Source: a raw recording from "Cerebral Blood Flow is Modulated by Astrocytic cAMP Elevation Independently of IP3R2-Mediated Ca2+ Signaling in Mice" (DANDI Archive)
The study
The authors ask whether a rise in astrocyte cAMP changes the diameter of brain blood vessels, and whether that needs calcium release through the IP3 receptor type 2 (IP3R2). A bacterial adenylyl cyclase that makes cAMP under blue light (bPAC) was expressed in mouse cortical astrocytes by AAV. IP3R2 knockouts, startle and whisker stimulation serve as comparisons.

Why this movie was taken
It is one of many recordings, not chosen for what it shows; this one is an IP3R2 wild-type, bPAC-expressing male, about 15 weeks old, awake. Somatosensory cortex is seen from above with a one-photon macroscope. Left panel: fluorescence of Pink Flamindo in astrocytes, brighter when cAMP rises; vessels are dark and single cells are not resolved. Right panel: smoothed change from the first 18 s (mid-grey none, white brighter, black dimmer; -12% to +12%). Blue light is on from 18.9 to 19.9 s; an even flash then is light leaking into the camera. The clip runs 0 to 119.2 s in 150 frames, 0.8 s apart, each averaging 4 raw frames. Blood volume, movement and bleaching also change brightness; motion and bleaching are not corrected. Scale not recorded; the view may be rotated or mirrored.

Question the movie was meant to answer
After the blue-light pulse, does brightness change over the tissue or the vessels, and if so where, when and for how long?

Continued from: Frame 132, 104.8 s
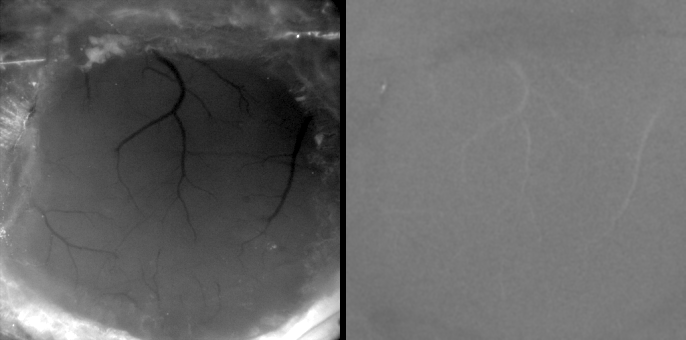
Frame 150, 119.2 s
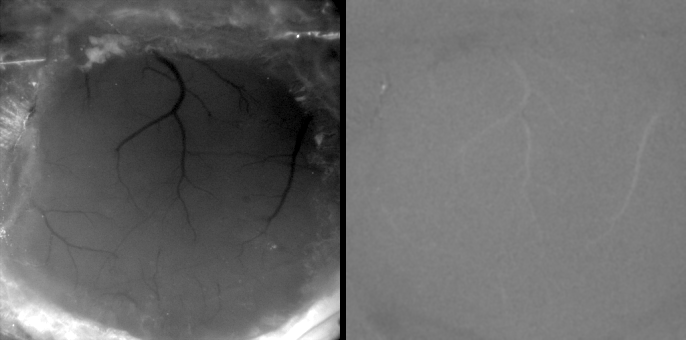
The cortex ends the recording in another spontaneous swing, 85-99 s after the blue light, with no late astrocyte cAMP response. From 107.2 to 116.8 s the central trunk and its daughter branch lose most of their paleness, a thin dark edge appears at the fork, and the tissue mostly lies 0.5-1% below baseline. By 119.2 s it is back at its starting level, the trunks are pale again, and the near margin has risen as well. Partial refilling with blood followed by emptying would fit the vessels, while the margin's share points to movement or illumination. The side trunk weakens but stays pale throughout.

Overall, the change clearly tied to the pulse is the broad cortical rise in Pink Flamindo. Relative to the near margin it was about 2-3% from 20.8 to 36 s, halved near 48-50 s close to the trunk root and near 58 s in the far half, and was gone by about 58 s and 72 s there. It probably reports bPAC-made cAMP. The large vessels showed no sustained dilation or constriction. Only the fine forked tree was darker while the signal was high, with peaks at 38.4 and 50.4 s. One wild-type recording cannot test the role of IP3R2.

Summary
Astrocytes wrap cortical vessels with their endfeet. Here blue light should drive bPAC to make cAMP, reported by Pink Flamindo, while haemoglobin absorbs the light and darkens the vessels. Before the pulse, cortex, vessels and non-cortical margins already swung together by up to about 1% or more (peaks 3.2-4.0 s and 17.6-18.4 s). The pulse hid the sensor behind leaked light at 19.2 s, with a tail at 20.0 s. By 20.8 s the cortex stood about 2-3% above the margin near the central trunk's root. That excess was nearly complete at once, held until about 36 s, halved near 48-50 s close to the trunk root and near 58 s in the far half, and ended by about 58 and 72 s. Fast synthesis by bPAC and later phosphodiesterase breakdown would fit. A fine forked vessel tree filled briefly at 37.6-39.2 s and 49.6-51.2 s. The large vessels repeatedly lost about a tenth of their darkness without widening, probably brief losses of blood that came with small movements; paired edges reflect a tiny, mostly standing displacement. The whole field, margins included, sank about 2% below baseline by 90 s and recovered by 119.2 s, so this is drift or movement and not cAMP.

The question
The movie answers partly. Tissue brightness rose broadly across the exposed cortex after the pulse, by about 2-3% relative to the margin, from 20.8 to 36 s, and was lost by about 58 s near the trunk root and 72 s in the far half. This probably reports astrocyte cAMP. Blue light alone barely changed Pink Flamindo in cultured cells [PMC5544736], so direct photoactivation is unlikely but untested here, and the first second is masked by leak. A second recording from this animal shows nearly the same time course, and a knockout recording a rise of similar shape. Vessel brightness changed too, but most swings resembled those before the pulse and were shared by the margins. The large branches kept their width within about 3%, so no sustained dilation is visible there. The exception is the forked tree: about 20% darker than before the pulse from 21 to 57 s, more than doubling at 38.4 s. Slight dilation of it is possible but unproven. One wild-type recording cannot test IP3R2.

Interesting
1. The forked tree darkens selectively, to over twice its pre-pulse darkness at 38.4 s and 1.6-1.7 times at 50.4 s, and between these peaks stays about a fifth darker until about 57 s, against a few percent in other fine vessels. It may be pial arterioles dilating. I am confident of the two peaks, moderately of the raised level, and little of the cause, since brighter tissue raises contrast. The repeat recording shows the raised level less selectively and no matching peak at 38 s. Two-photon imaging of diameter and flow, with pupil and movement tracking over repeated trials, would test this.

2. The cortical excess appears within about a second of the pulse, then stays level for about 15 s. bPAC synthesis may briefly balance phosphodiesterase breakdown. I am fairly confident of the time course, less of its cause. Phosphodiesterase inhibition should prolong it; bPAC-free mice and a cAMP-insensitive sensor would expose light artefacts.

3. The rise is uneven: a patch beside the upper central trunk is slightly brighter, and the tissue farthest from that trunk's root gains most and keeps its excess about 10 s longer at half height. The repeat recording shows the same pattern, so it is a property of this cortex. Expression, light delivery or local cAMP clearance could differ. Confidence is high for the pattern, low for its meaning. Illumination maps and post-mortem expression mapping would separate these.

